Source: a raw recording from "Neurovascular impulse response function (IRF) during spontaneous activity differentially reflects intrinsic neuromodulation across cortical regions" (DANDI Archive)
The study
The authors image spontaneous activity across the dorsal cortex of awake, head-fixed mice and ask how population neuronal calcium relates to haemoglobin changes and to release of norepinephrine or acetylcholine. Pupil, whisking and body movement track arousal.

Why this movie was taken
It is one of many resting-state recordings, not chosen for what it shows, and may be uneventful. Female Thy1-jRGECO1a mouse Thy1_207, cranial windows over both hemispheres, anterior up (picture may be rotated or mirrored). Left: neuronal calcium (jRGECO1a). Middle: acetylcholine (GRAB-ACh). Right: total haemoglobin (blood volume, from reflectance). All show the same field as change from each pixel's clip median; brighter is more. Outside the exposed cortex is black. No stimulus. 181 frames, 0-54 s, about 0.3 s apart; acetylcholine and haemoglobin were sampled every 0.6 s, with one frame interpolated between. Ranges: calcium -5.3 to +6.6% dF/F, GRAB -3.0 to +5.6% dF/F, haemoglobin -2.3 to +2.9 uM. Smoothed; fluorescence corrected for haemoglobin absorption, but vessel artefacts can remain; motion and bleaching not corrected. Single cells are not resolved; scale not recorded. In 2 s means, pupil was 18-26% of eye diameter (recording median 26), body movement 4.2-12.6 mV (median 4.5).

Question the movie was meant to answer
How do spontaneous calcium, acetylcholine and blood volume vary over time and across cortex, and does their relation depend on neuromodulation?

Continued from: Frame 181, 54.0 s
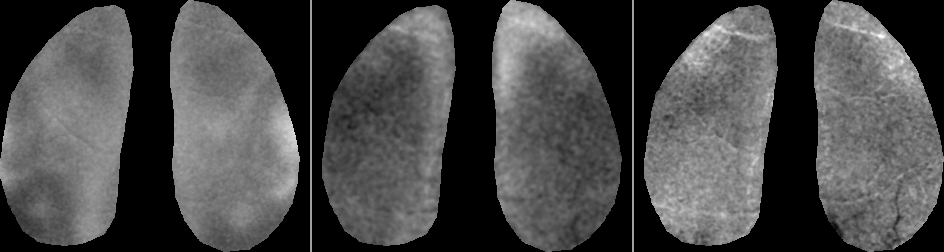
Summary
Excitatory neurons of the resting dorsal cortex kept switching among regional, often mirrored states. Callosal, thalamic or shared neuromodulatory input could link the hemispheres. Calcium surged across most cortex at 3.3, 15.6, 19.5, 21.0, 37.2-38.4, 42.9 and 44.1-44.4 s, usually breaking up within about a second. Paired or widespread pauses came at 3.9-4.5, 12.9, 30.3, 39.3 and 53.1 s, suggesting withdrawn excitation or recruited inhibition. One-sided events, such as the focus at 28.2 s and the silence at 42.6 s, added local drive.

Basal forebrain axons probably released acetylcholine in brief episodes, because GRAB-ACh rose in medial frontal cortex every 2-4 s or so (strongest at 1.8, 15.6, 21.0, 38.4 and 44.4 s), usually while central and medial neurons were active, and faded within about a second.

Focal firing was followed by local filling, on average about 0.5 uM and greatest 0.9-1.2 s later. It was largest in frontal and anterolateral cortex, with branching vessels at 10.2, 25.2 and 49.2-50.1 s, and small elsewhere. Broader swings in blood volume and shifting vessel edges point to systemic change, movement or aliased breathing.

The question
The movie answers the first part well for one short clip and the neuromodulation part only in part. Calcium varied fastest and in the most regions; acetylcholine came in brief, mainly medial frontal episodes; blood volume lagged calcium locally by about a second, near the 1.5 s used in other awake mice (PMC10592480). Medial frontal acetylcholine went with central calcium (r = 0.63) and, in 2 s bins, with whisking (r = 0.67); both relations recurred in another recording of this mouse and in a second mouse. Blood volume did not go with whisking. Strong local firing (28.2 s) and frontal hyperaemia (49.2 s) occurred without an acetylcholine surge. Anterolateral coupling looked weaker when whisking was higher, but not beyond chance, so this clip does not show that neuromodulation changes coupling. Outside medial frontal cortex GRAB largely followed blood volume, so overcorrected absorption is hard to exclude there.

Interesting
1. Acetylcholine rises recur in the same medial frontal territory, although calcium at those moments is strongest centrally and blood volume has no frontal focus. Cholinergic axons elsewhere track whisking and are partly heterogeneous (PMC10238096), and facial twitches release more acetylcholine in prefrontal than auditory cortex (PMC13251989); rostral basal forebrain neurons that project to prefrontal cortex (PMC8654357) could supply this territory, or sensor expression may be uneven. I am confident in the pattern, less in its cause. Imaging cholinergic axon calcium and an ACh-insensitive GRAB mutant would test it.

2. Vessels fill after focal firing in most regions, but by about 1.2 uM frontally against 0.3 uM farther back. Regional vascular reactivity, burst duration or window optics could explain the difference. Confidence is moderate, since bursts overlap in time; matched optogenetic stimulation in both regions, with two-photon arteriole diameter, would separate them.

3. Pauses interrupt activity and reverse within about 0.3-0.6 s (39.3-39.9, 51.3-51.6 s), and at 42.6 s one took nearly a whole hemisphere while the other fired. They may be local down-states with often shared onset but independent recovery. I am fairly sure of the pauses, unsure of the mechanism; bilateral electrophysiology with callosal or thalamic silencing would test it.

